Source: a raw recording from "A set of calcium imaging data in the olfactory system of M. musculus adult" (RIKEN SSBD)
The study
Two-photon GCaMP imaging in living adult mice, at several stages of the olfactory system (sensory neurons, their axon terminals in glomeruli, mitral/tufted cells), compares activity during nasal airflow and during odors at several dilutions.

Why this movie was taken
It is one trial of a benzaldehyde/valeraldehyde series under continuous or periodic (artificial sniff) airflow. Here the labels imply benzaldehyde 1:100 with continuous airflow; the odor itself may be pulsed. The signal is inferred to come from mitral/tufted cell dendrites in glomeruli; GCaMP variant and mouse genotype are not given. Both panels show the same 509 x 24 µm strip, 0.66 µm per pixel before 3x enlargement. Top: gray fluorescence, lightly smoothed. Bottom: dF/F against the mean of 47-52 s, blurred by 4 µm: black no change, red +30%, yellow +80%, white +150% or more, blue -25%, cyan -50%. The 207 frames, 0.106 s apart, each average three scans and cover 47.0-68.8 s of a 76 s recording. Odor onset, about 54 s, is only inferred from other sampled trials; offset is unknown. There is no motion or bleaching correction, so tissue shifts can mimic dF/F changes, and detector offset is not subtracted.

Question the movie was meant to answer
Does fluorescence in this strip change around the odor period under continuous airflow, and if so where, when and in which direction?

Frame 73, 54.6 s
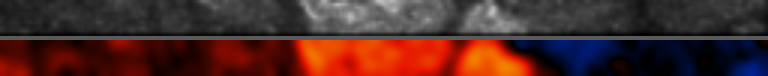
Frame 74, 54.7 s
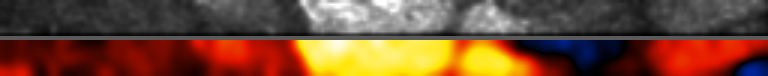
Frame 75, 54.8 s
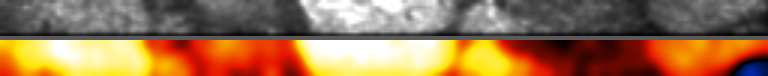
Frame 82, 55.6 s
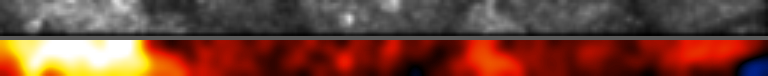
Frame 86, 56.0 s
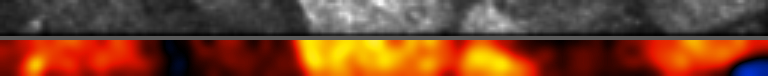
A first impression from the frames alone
The brightest tuft changes phase during the train, from joining the early group to joining or lagging the late group. Seen: at the first response (54.6 s) the brightest tuft rises in the same frame as the neighbour, about 0.2 s before the end tuft's full burst. At 56.0 s it is again high while the end tuft is still in its trough. From about 56.7 s it locks to the end tuft, in opposition to the neighbour, and at 60.4 s it is about 0.1 s late. Inference: its response latency within each pulse lengthens by roughly 0.2 s or more as the train proceeds, as expected if adapting input or building inhibition delays burst threshold. Phase would then be a state of the circuit and not a fixed label of the glomerulus. The notes describe the locking but not this shift.

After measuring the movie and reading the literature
One glomerulus loses the start of its bursts
In all four benzaldehyde trials examined, one glomerulus in a mouse's olfactory bulb fires early at first, falls silent for one cycle, and by the fifth cycle starts 0.12-0.17 s later relative to one particular other glomerulus, because the front of its burst is mostly gone.

First, what cannot be tested: valve times, sensory input and unaveraged scans are absent. So absolute latency, cause and site remain open. What follows is relative timing in one strip, presumably of one animal.

During benzaldehyde several glomeruli burst every 0.60 s, ten times. At the first pulse the brightest glomerulus rises 0.13 s before the end tuft. It is silent at the second pulse, leads by 0.10 s at the third, and from the fifth to the ninth rises with the end tuft to within about 0.02 s. The shift is 0.12 s, and the three other benzaldehyde trials repeat it (0.13, 0.17, 0.16 s), making four of four, each with the skipped pulse. Neither of two valeraldehyde trials shows a later shift.

The pixels support this as real. All seven slices of the glomerulus agree. Three-scan averaging and leftover calcium were simulated with a fixed latency: they give at most about 0.07 s, and only with burst widths opposite to the data. Movement was small.

The meaning is narrower than 'latency lengthens'. Compared with the end tuft, the leading edge of the deconvolved burst moves 0.12-0.19 s while its falling edge moves only 0.02-0.04 s. Clipping the front off burst 1 describes the later bursts better than sliding it in 24 of 24 overlapping comparisons, but sliding still describes them fairly well. The change is a step finished by the fifth pulse. The apparent final lag is mostly a longer last burst, seen in four of four trials.

Several measurements count against a simple story. The first burst of the two comparison tufts is itself about 0.1 s early on the later pulse clock, and on that clock the falling edge of the brightest glomerulus also moves, by 0.09-0.13 s. The right tuft changes timing too, in the opposite direction. The interval between neighbour and end tuft is steady only with continuous airflow.

The likeliest cause is adaptation or inhibition left by the huge first burst, removing the front of later ones; an early tufted-cell part fading is nearly as good. These are inferences. Losing rhythmic airflow is not needed, since two of two periodic trials show as large a shift.

The nearest opened paper, PMC4672005, reports lower peaks and 4-24 ms delays between first and seventh sniffs. What remains is a larger shift with a skipped cycle, in one glomerulus. The probable source paper, Iwata et al. 2017, is about phase stability and may plot these trials, but could not be opened. This is a real, strong example of a known kind.

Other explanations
1. Leftover calcium or frame averaging (under 5%). Fixed-latency simulation: about 0.015 s at most with constant width; about +0.07 s only if burst 1 is narrower than later ones, opposite to the data; wrong sign if wider. Observed 0.12-0.17 s.
2. Unchanged burst sliding later (about 15%). Against: clipping fits better in 24 of 24 and the falling edge moves little E-locked. For: sliding still explains about 76-90% of variance, and on the pulse clock the falling edge does move 0.09-0.13 s.
3. Change of cell mix, an early tufted-cell part fading and a later mitral-cell part staying (about 25%, overlaps the best explanation). Cells are not resolved; PMC6597857 found tufted and mitral latencies overlapping.
4. First odor pulse arriving differently (under 10% for the relative shift). It may explain the common 0.1 s early burst 1 in E and N, but not B moving against both, nor the skipped pulse.
5. E moving rather than B (about 5%). B also moves against N in 4 of 4 (0.13, 0.13, 0.20, 0.24 s), although in periodic trials part of that is N becoming earlier.
6. Tissue movement or focus (under 5%). y shift 0.2 px or less, x 1-3 display px around B; one 110 px value at the left end is a failed registration.
7. Loss of rhythmic airflow destabilises phase. Not supported as the cause here: the shift is as large or larger in 2 of 2 periodic trials.

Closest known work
Nearest, opened: PMC4672005, Neural Coding of Perceived Odor Intensity. Mitral/tufted spikes in awake mice, first vs seventh sniff: lower peaks and delayed excitation (median 4.1 ms; sharp responses 15.3 ms by cross-correlation, 23.9 ms directly). Same: latency grows with repeated sampling as amplitude falls. Left as new: a 0.12-0.17 s relative onset shift in one glomerular calcium signal, by loss of the burst front, with a skipped second cycle.
PMC8059884 (passages opened): glutamate input to glomeruli adapts, facilitates or is biphasic across inhalations, and its pattern decorrelates; latency differences were described as consistent across repeated inhalations. Differs: input signal, and no within-train onset jump in the passages read.
PMC6597857 (passages opened): tufted and mitral timing after single inhalations; fast feedforward inhibition proposed for long latencies.
PMC8127944 (passages opened): plume-driven wide-field imaging; nothing matching in the passages returned.
Not opened, titles and openings only: PMC6030445, PMC6325545, PMC3610170, PMC5719977.

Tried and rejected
Leftover calcium and frame averaging: simulated, too small or wrong sign. Saturation: excluded pixels, all slices agree. Decay constant 0.2-0.4 s: clipping still fits better, though the E-locked falling-edge shift varies from about -0.03 to +0.07 s. The earlier claim that the end of the burst stays in place was narrowed: it holds relative to E, not on the extrapolated pulse clock. Treating every other tuft as a steady reference was dropped: R shifts, and E-N is steady only with continuous airflow. Fixed-window rate onsets that hit the window edge in N, R and valeraldehyde, and burst 4 of B, were not used. Dilution could not be tested: every movie offered is 1:100. The files hold three-scan means and a smoothed 24 µm strip, so raw scans, other depths and unsmoothed pixels were unavailable.

